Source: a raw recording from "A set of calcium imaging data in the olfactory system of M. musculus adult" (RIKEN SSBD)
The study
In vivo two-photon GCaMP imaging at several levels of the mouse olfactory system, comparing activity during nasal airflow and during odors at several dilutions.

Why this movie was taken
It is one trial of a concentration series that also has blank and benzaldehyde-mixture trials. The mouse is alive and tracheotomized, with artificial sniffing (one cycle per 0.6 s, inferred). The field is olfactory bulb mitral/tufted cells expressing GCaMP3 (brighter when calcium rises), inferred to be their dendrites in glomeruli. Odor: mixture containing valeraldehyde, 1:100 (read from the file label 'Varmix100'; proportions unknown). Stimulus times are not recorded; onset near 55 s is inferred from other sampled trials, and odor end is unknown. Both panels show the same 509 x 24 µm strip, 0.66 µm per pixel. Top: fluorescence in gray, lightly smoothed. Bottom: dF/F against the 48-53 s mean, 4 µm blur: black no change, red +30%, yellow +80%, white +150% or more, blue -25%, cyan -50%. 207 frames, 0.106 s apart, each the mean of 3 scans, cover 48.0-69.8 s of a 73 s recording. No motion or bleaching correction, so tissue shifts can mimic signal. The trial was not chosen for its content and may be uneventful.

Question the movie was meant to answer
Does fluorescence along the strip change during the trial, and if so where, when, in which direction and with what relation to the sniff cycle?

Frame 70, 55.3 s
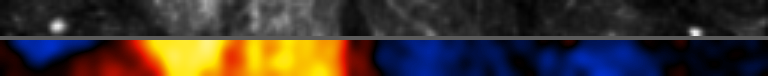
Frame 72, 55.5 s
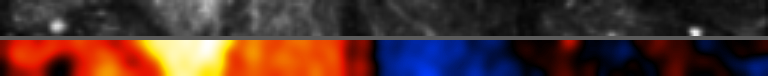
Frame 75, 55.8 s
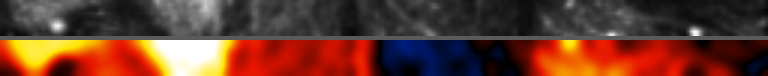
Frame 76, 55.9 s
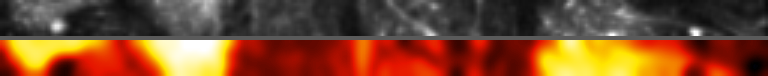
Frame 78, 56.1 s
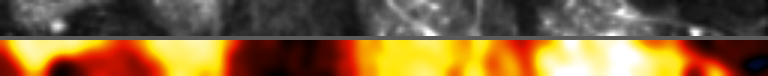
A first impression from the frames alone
A glomerulus-sized patch fires for one sniff, then loses both its calcium and its sniff beat while odor probably continues. Seen: the patch rises at 55.1-55.3 s to about 70%, falls nearly smoothly to baseline by about 56.2 s and slips about 8% low. It shows almost no beat through 61.7 s, although it beat before odor and the central and right-hand patches are renewed every 0.6 s. Inference: a fall this close to free sensor decay suggests input or spiking stopped within a few tenths of a second. Depolarization block of sensory neurons or mitral/tufted cells, presynaptic inhibition of axon terminals, or strong periglomerular inhibition could do this. The earlier summary reports that the same place stayed sniff-locked at 1:2700, and at 1:900 fired, fell silent and fired again at about 62-66 s. A block that lifts as odor clears fits that pattern. Losing the beat as well as the level is the key point, because simple adaptation to odor need not abolish airflow-timed input.

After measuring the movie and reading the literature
Strong odor silences a glomerulus after one sniff
In one mouse, a glomerulus-sized patch of the olfactory bulb fired on every sniff of a weak odor, but on only the first sniff of the strongest one, after which it went quiet and lost its airflow rhythm; in one trial at an intermediate strength it fell silent and then fired again about when the odor seems to have ended.

What could not be tested comes first: the movie shows mitral/tufted dendrites in one mouse, one trial per dose, with no sensory axons, blockers or odor trace. The cause of the silence is inferred.

What is seen is clear. With the strongest odor (1:100), one patch the width of a glomerulus more than doubles its fluorescence at 55.1-55.3 s, is back at baseline by 56.4 s and settles about 15% low. None of the next ten sniff cycles lifts it, though the central patch is renewed on each cycle from 56.7 s. Its pre-odor beat falls by about 90%, to noise level; four of four sub-regions agree and injected beats are recovered. Movement, averaging and display scaling do not explain it.

The other movies show dose order. The patch fires on 11 of 11 cycles at 1:2700, about three shrinking ones at 1:900, and one at 1:100; a neighbour runs down in the same order, more slowly. At 1:900 the first patch stays silent for four seconds, then gives six sniff-locked responses from about 61.9 s that grow and shrink, as if falling odor passed through a usable range.

I favour excess input: sensory neurons held in strong adaptation or block. Several measurements cut against a strong version. The restart occurs in one of four silenced patch-trials. Loss of the beat, the first reader's key argument, also follows odor in trials with no silencing and recovers over several seconds, so it marks strong drive in general. The fall is slightly slower than the patch's own decay after odor. And the right and central patches rise at 55.83-55.94 s, when the second response was due, so inhibition from them is possible in time; I withdraw my earlier argument against it. Against inhibition, the visible neighbours are equally bright in two trials where the patch keeps firing, and it restarts before the central patch dims. Glomeruli outside the strip are unseen.

Non-monotonic dose responses of bulb output are known and attributed to inhibition (PMC11908152). Mouse sensory neurons that fail to spike on repeated stimulation are known (PMC8092659). Fast glomerular adaptation at high concentration is known from Lecoq and colleagues (not openable). I found no report of a sniff-locked restart at odor end, but the probable source paper was not readable and may contain it. Imaging sensory axons in this glomerulus at 1:100 and 1:900, with repeats and a measured odor pulse, would decide.

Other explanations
1. Inhibition from other glomeruli, about 0.25. For: grows with dose; PMC11908152 attributes rise-then-fall dose curves to it; central and right patches rise in time to suppress sniff two. Against: visible neighbours are as bright in two trials where P2 keeps firing, and P2 restarts before the central patch dims. Glomeruli outside the 24 um strip are unseen.
2. Intraglomerular or presynaptic inhibition, about 0.1. For: local. Against: must abolish the beat for 5 s and lift within about one sniff at 1:900.
3. Depolarization block of mitral/tufted dendrites, about 0.07. Against: calcium would be expected to stay high; it sits 15% below baseline.
4. Lasting fatigue or adaptation without release, fits 3 of 4 silenced patch-trials (no rebound). Against: P2 at 1:900. It overlaps with the adaptation form of the best explanation.
5. Off-response or post-inhibitory rebound at 1:900: possible in that single trial. Against: six sniff-locked responses that grow then shrink.
6. Brief pulse of one mixture component (others continuing), about 0.03. Against: 11 of 11 cycles at 1:2700, and the restart.
7. Motion, focus, averaging or display artefact, below 0.02.

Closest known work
Nearest that I opened: PMC11908152 (passages). Nearly half of mitral/tufted glomeruli in awake mice have rise-then-fall dose curves, attributed to bulbar inhibition and stated not to be rapid adaptation. Same: less output at high dose. Differs: there the response is smaller during the odor; here the first sniff is large and the next ones fail.
Nearest in kind, not opened: Lecoq, Tiret and Charpak 2009, 'Peripheral adaptation codes for high odor concentration in glomeruli' (PMC6666444; not in the open collection; cited). From memory: rat glomerular responses adapt within a few inhalations at high concentration with reduced terminal calcium.
PMC8092659 (passages): mouse sensory neurons spike unreliably or not at all on repeated stimulation around 5 Hz; prolonged current in NCKX4 knockouts inactivates sodium channels. Possible mechanism; no glomeruli.
PMC8474650 (passages): bulb output adapts over odor presentations separated by 6 s; slower.
PMC9352350 (one passage): rare sensory inputs decline before odor end, presumably by adaptation.
PMC3578271 (passages): off-responses in single juxtaglomerular neurons.
PMC9925048 (passages): transient and offset patterns in locust receptor neurons.
Left as possibly new: the sniff-locked restart at about odor end, one event.

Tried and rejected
Motion and focus, frame duplication, saturation, ROI choice, insensitive beat test: all rejected. Shift of the beat to another frequency: not seen. Withdrawn by me: that P2 falls before its neighbours rise and so cannot be inhibited by them; onset times do not support it. Rejected: beat loss as the decisive clue, since it follows odor without silencing. Tested and not supported: brightness of visible neighbours as predictor of silence; calcium is slow and the strip narrow, so this is weak evidence.

